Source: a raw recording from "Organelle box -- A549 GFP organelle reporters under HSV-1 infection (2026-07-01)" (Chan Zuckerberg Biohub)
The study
Live A549 human lung adenocarcinoma cells, each well carrying one GFP-tagged organelle marker, were left uninfected or infected with mCherry-tagged herpes simplex virus 1 (HSV-1) at MOI 3 and imaged on a spinning-disk confocal.

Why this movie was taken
It is one of 16 fields of infected well B2 with the chromatin marker; 9 fields of uninfected well A2 are the control. The collection pairs organelle reporters with virus, DNA and label-free signals. Top left: GFP-tagged H2BC21 (chromatin), maximum projection that may not span the cells' whole depth. Top right: label-free phase reconstructed from brightfield, one plane. Bottom left: the virus's mCherry, which fills infected cells, one plane. Bottom right: Hoechst (DNA), one plane. Seven frames, at 0, 3, 6, 9, 12, 15 and 18 h after virus was added; 0.351 µm per pixel. Cells can move, divide or detach unseen between frames. Fluorescence is reduced in size, with gamma 0.7 and fixed contrast; the brightest parts can saturate. Bleaching, drift and focus are uncorrected. Fields of one well may overlap and are not independent replicates. The field was not chosen for what it shows.

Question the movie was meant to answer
Do the chromatin marker, DNA stain, viral mCherry signal and cell shape change over 18 h after virus is added, and if so when and in which cells?

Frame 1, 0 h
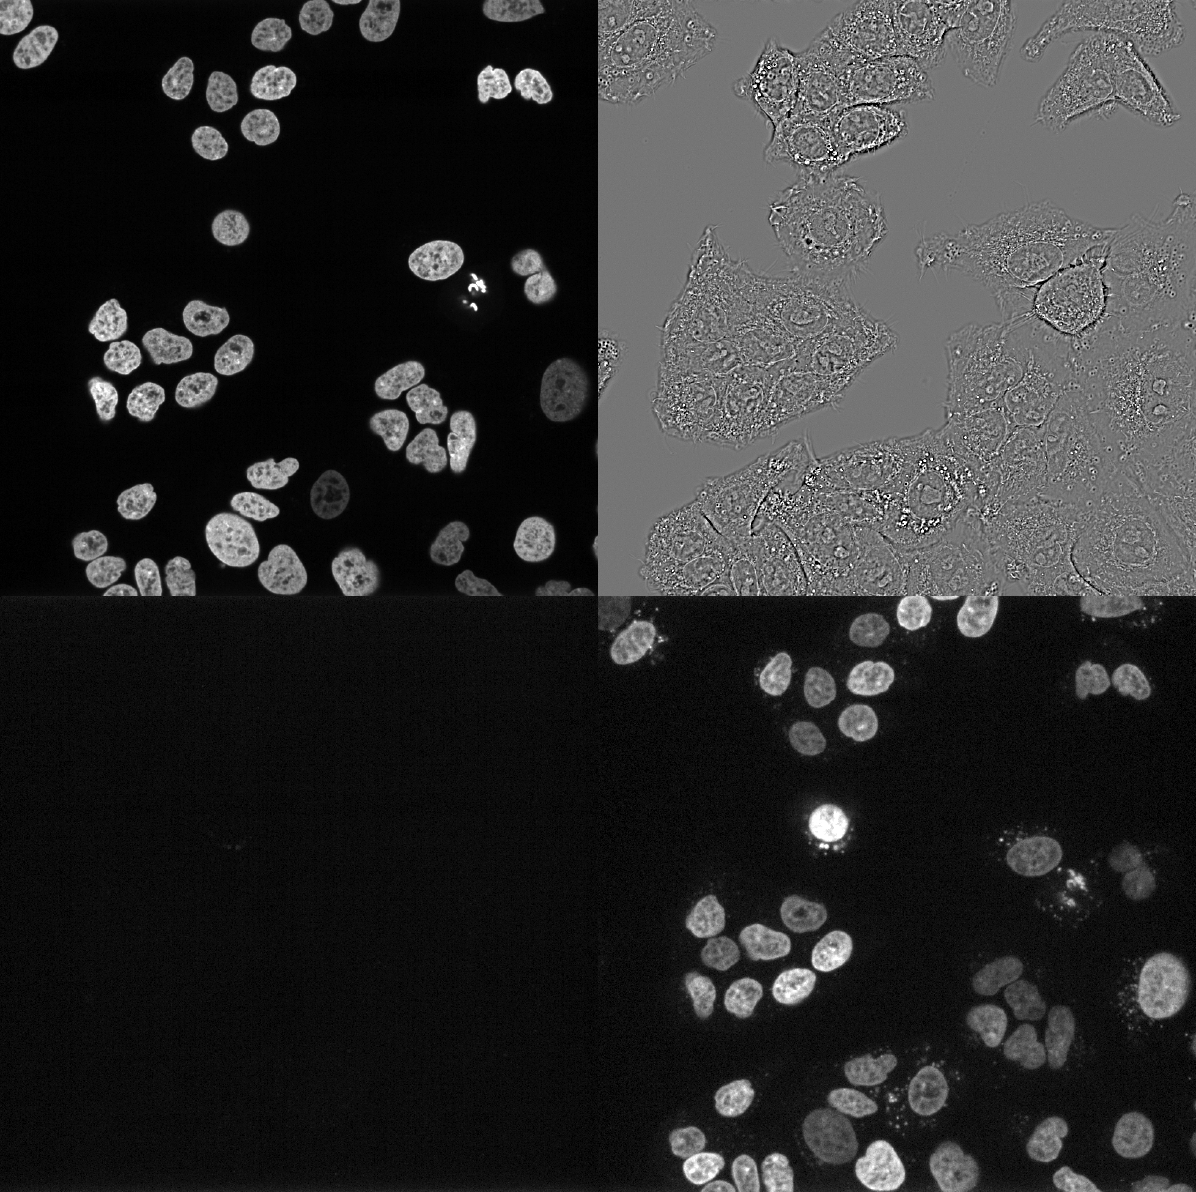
These are A549 lung epithelial cells, flat and growing in cohesive islands. GFP-tagged H2BC21 is built into their nucleosomes and so reports chromatin packing, while Hoechst reports DNA. HSV-1 normally fuses with the cell, travels along microtubules to nuclear pores and injects its genome. In other work, immediate-early, early and late genes then follow in turn, and growing replication compartments push host chromatin toward the nuclear rim. The experiment asks whether and when that remodelling, viral mCherry and cell rounding appear in each cell.

At 0 h the cells look uninfected in every channel. Interphase nuclei hold mottled H2B with dark holes where nucleoli exclude chromatin, and the cells are well spread with intact contacts. H2B brightness differs between nuclei, probably from unequal reporter expression. One rounded cell carries very bright, compact, irregular H2B clumps, probably mitotic chromosomes, though a dying cell could look similar.

No cell is filled with mCherry, as expected before viral genes can be expressed. The only specks lie beside the nucleus of a lone cell with the brightest Hoechst, where Hoechst granules also sit. They are more likely autofluorescent or dye-loaded vesicles than infection. MOI 3 predicts that most cells will receive virus, but entry is not visible here.

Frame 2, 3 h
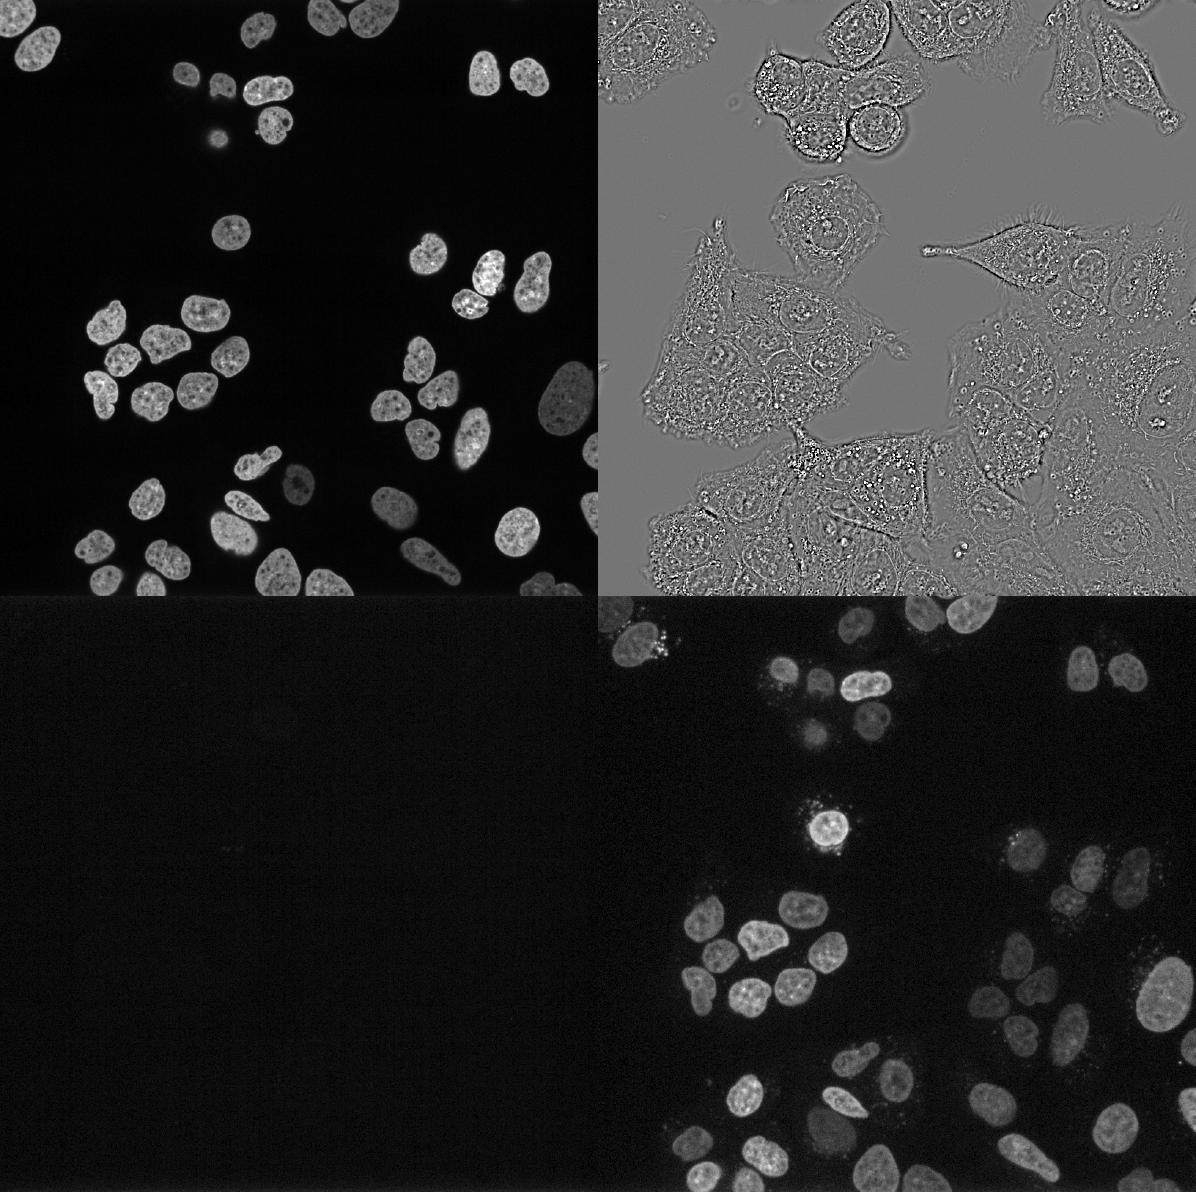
HSV-1 gene expression has probably begun in one cell. A faint, even mCherry fill, absent at 0 h, now marks one rounded cell at the edge of the small upper island, and no other cell is clearly above background. Its nucleus is still mottled, so reporter comes before any large chromatin cavity here. The specks beside the lone cell persist without spreading, which favours autofluorescence.

The mitotic reading from 0 h holds: two adjacent small nuclei with bright, coarse H2B lie where the compact chromosomes were, and the daughters have flattened back into the sheet. HSV-1 did not stop this division, which had probably begun before viral proteins could act.

The clearest shape change is in the same upper island, where cells pull in and two are nearly spherical. Three nuclei there show roughly 40 to 60% less projected area and one is a dim, blurred disc, but rounding may have lifted them partly out of the imaged depth. The neighbour beside the dividing pair has also narrowed to a thin tail. Early infection could loosen adhesion, though stress or normal motility could do the same. Most other cells stay spread, with no clear chromatin margination.

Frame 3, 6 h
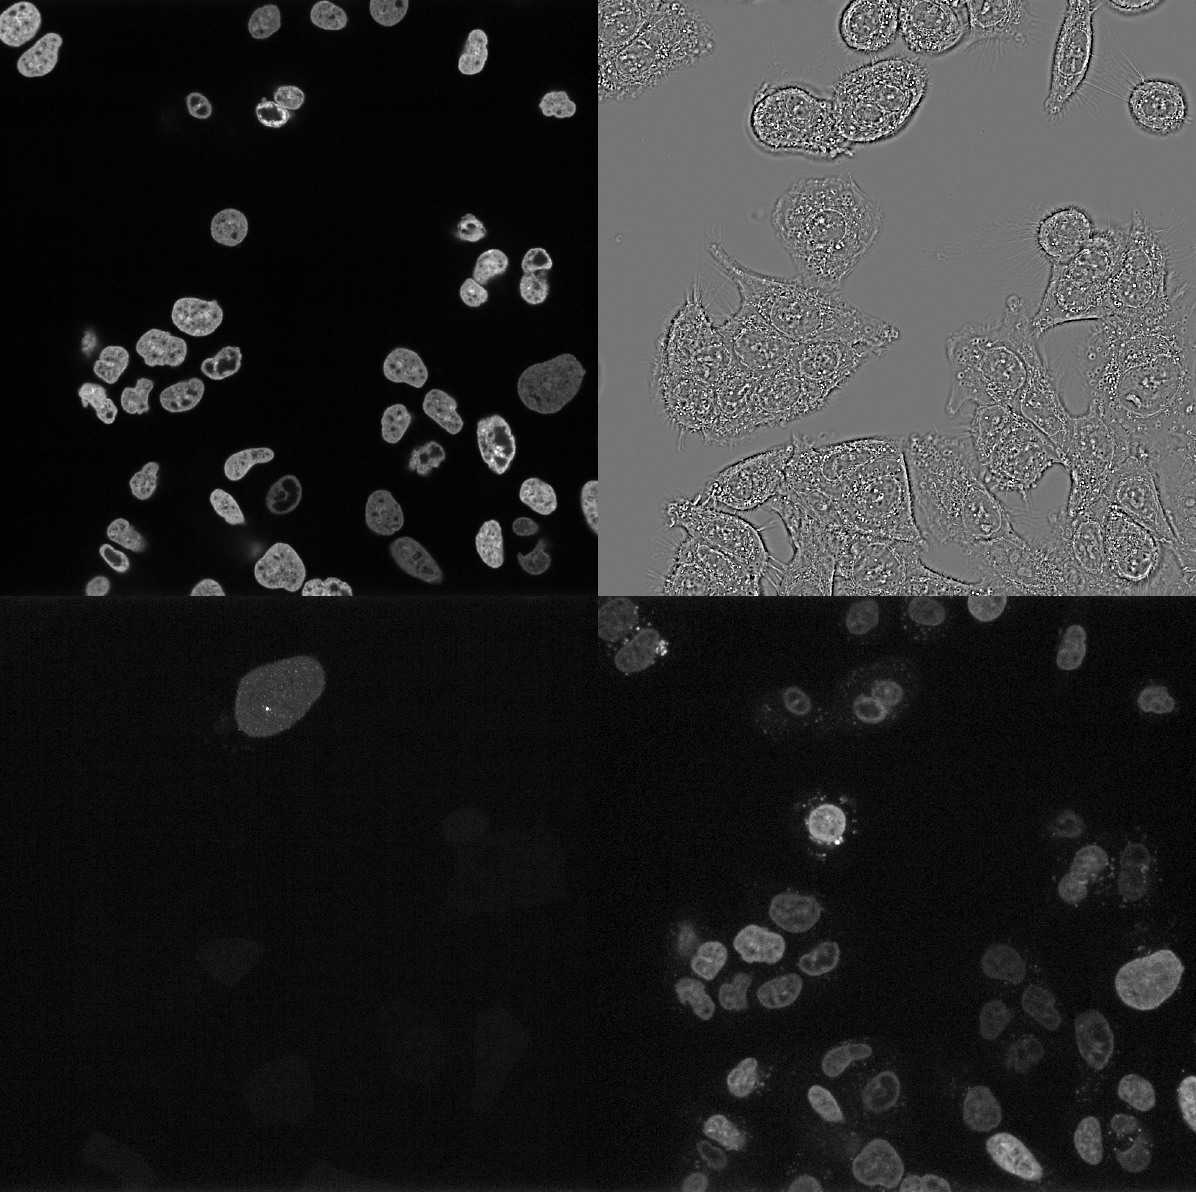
HSV-1 is now remodelling nuclei in a subset of cells. Several nuclei that were mottled at 3 h have large H2B-poor cavities, with chromatin pushed into a bright rim or coarse clumps. Hoechst dims in the same places, so host DNA is displaced along with the tagged histone. The cavities are much larger than the earlier nucleolar holes and are probably viral replication compartments, though no viral DNA or protein marker confirms this. In other cells, H2B displacement and compartment growth run together (PMC6832731).

Viral mCherry fits that reading: it strongly fills the upper-island area that includes the faint cell of 3 h and weakly fills about nine other cells or areas, which contain nearly all the clearly hollow nuclei. This strengthens infection as the cause of that island's contraction. The brightest area encloses two nuclei, one strongly marginated, where separate cells lay before. To the right, one faint, even fill spans the two still-mottled daughters of the earlier division and a neighbour with a partly hollow nucleus. Cell fusion would explain both, although overlap remains possible.

The tailed cell has rounded up with a clumped, hollow nucleus. Another rounded cell, at the upper right, lacks both signs, so rounding alone is not diagnostic. Many nuclei remain mottled, suggesting asynchronous or unequal infection.

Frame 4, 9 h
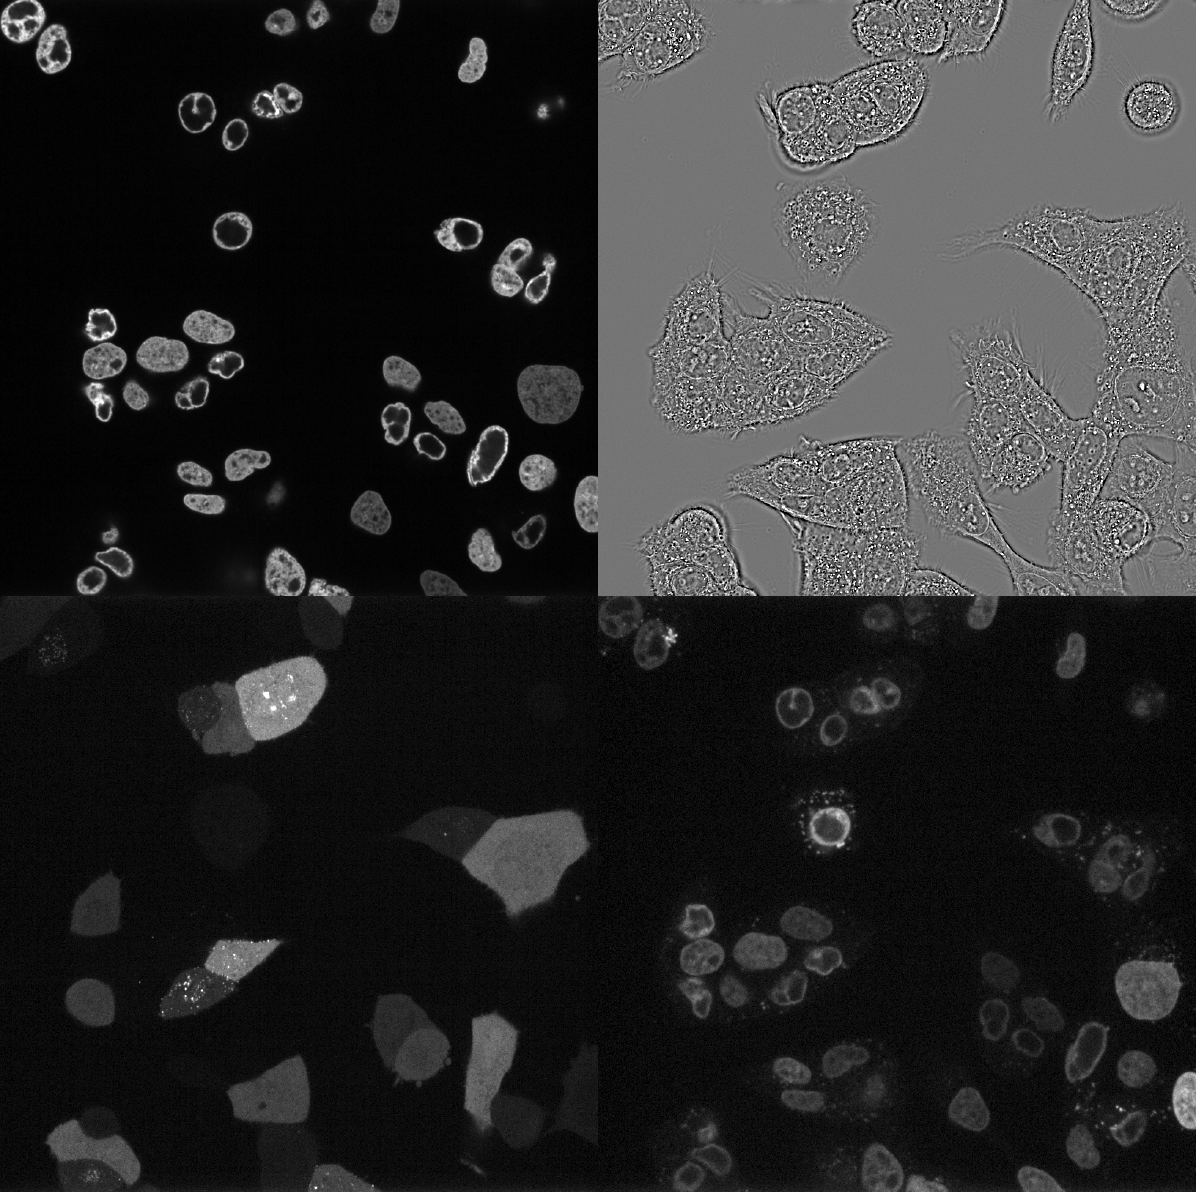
HSV-1 gene expression and nuclear remodelling are now widespread but still uneven. Viral mCherry fills many cells across the islands, and every clearly hollow nucleus, just under half of those in view, lies in a cell with mCherry. The converse fails: at the right edge a cell with weak mCherry still has a mottled nucleus, so reporter can come before large cavities. Most other mottled neighbours lack mCherry, so infection is probably delayed or absent there. The lone Hoechst-bright cell changes in both ways within this interval, gaining a hollow nucleus and a weak but even mCherry fill, so its order cannot be read.

In the brightest upper cell, both enclosed nuclei are now marginated, and the mCherry includes large bright foci, perhaps protein aggregates or vesicles. At the right, the area holding the daughters and their neighbour has brightened about forty-fold yet stays even around all their nuclei, with a sharp step only at the tailed cell. This makes a shared cytoplasm, and so fusion, likely.

The formerly tailed cell has spread again despite a larger nuclear cavity, so its rounding was reversible. The isolated round cell at the upper right has small, bright H2B fragments and diffuse Hoechst, which could mean damage or a nucleus partly outside the imaged depth. A faint, even mCherry fill shows that it is infected.

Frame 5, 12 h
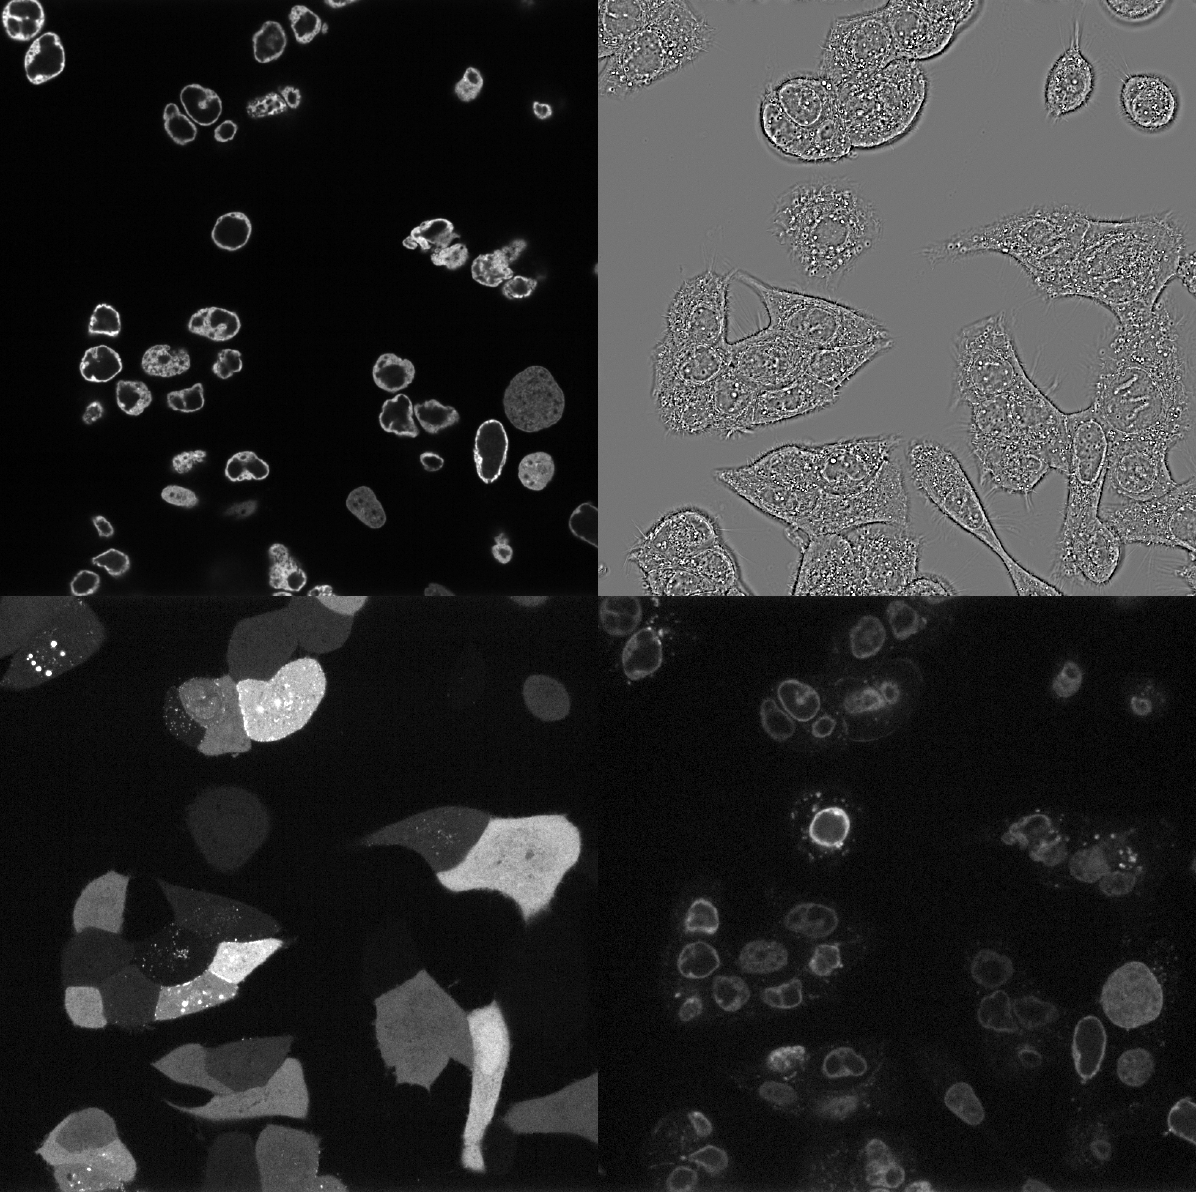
HSV-1 has taken over most of the remaining cells, as a later-starting group catches up. In the large left island, nuclei still mottled at 9 h now have H2B broken into coarse networks or pushed to rims around cavities, and Hoechst follows. Viral mCherry now reaches nearly all of this island, though unequally, and rises in cells already expressing it. The lone Hoechst-bright cell keeps its hollow nucleus while its mCherry rises about fourfold. Such staggering is known: in other work the onset of HSV-1 mCherry differs by more than 3 h between cells even at MOI 5 (PMC5671993).

The isolated round cell rises about tenfold in mCherry around a small ring-shaped nucleus, so it is still making or maturing viral reporter. Its small neighbour, dark until now, retracts to a teardrop as its first nuclear cavity and a trace of mCherry appear together. In the central island, the initially dimmer of two touching cells has caught up, so their mCherry levels match and no border shows; equal expression explains this without fusion.

The giant cell now carries a very faint mCherry haze while its nucleus is still mottled, again reporter before visible remodelling. The smaller cell beside it and a lower cell narrowed to a spindle stay mottled and dark, so shape change alone still does not prove infection.

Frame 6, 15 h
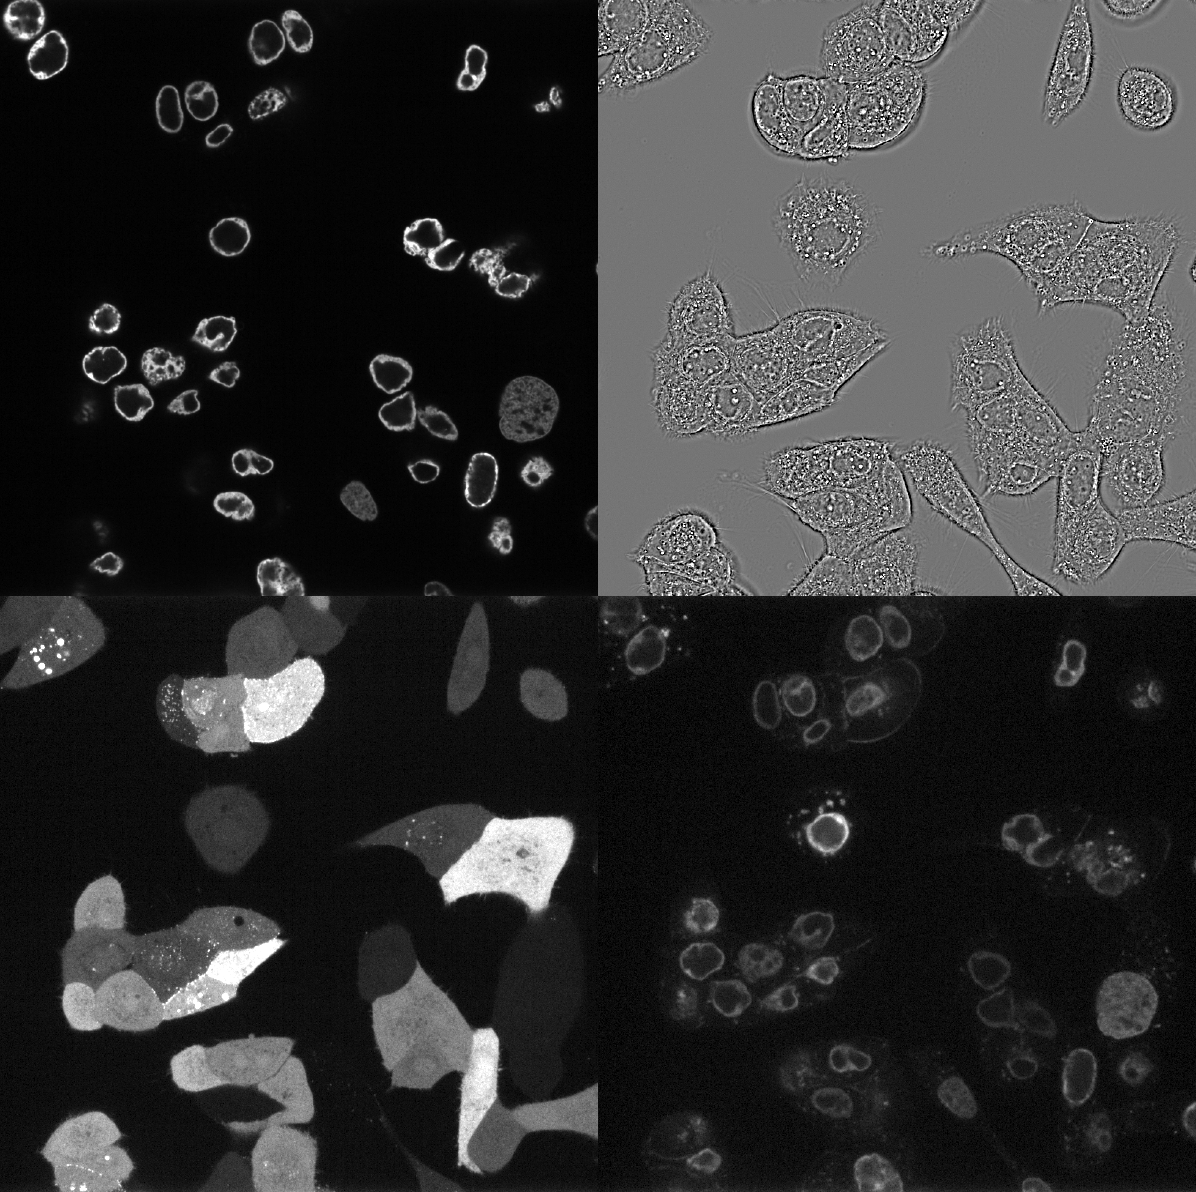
Infection is now reaching most of the 12 h holdouts. The giant cell's faint, even mCherry rises about fourfold, and its H2B coarsens around more and larger gaps; the smaller nucleus beside it has collapsed from smooth and mottled to clumped as its cell first shows mCherry. In the large left island, a weakly lit cell fills with mCherry and the gaps in its chromatin network widen. In the lower island, a cell that was dark with a mottled nucleus gains weak mCherry and a marginated nucleus in the same interval. The small cell at the upper right, previously almost dark, now expresses mCherry strongly while respreading into a spindle around a bilobed, marginated nucleus. The mottled spindle cell lower down still has little or no mCherry, so it may be uninfected or delayed.

Sharp steps in mCherry between touching cells persist, arguing against general cytoplasmic mixing. In the central island one such step encloses a dimmer cell around its own nucleus. The multinucleate area at the right is an exception, still evenly filled around several nuclei.

Most infected cells remain attached. Even the round cell, its H2B now in irregular fragments, gains mCherry, suggesting its membrane is still intact. A few left-side nuclei have blurred or faded, perhaps by leaving the imaged depth.

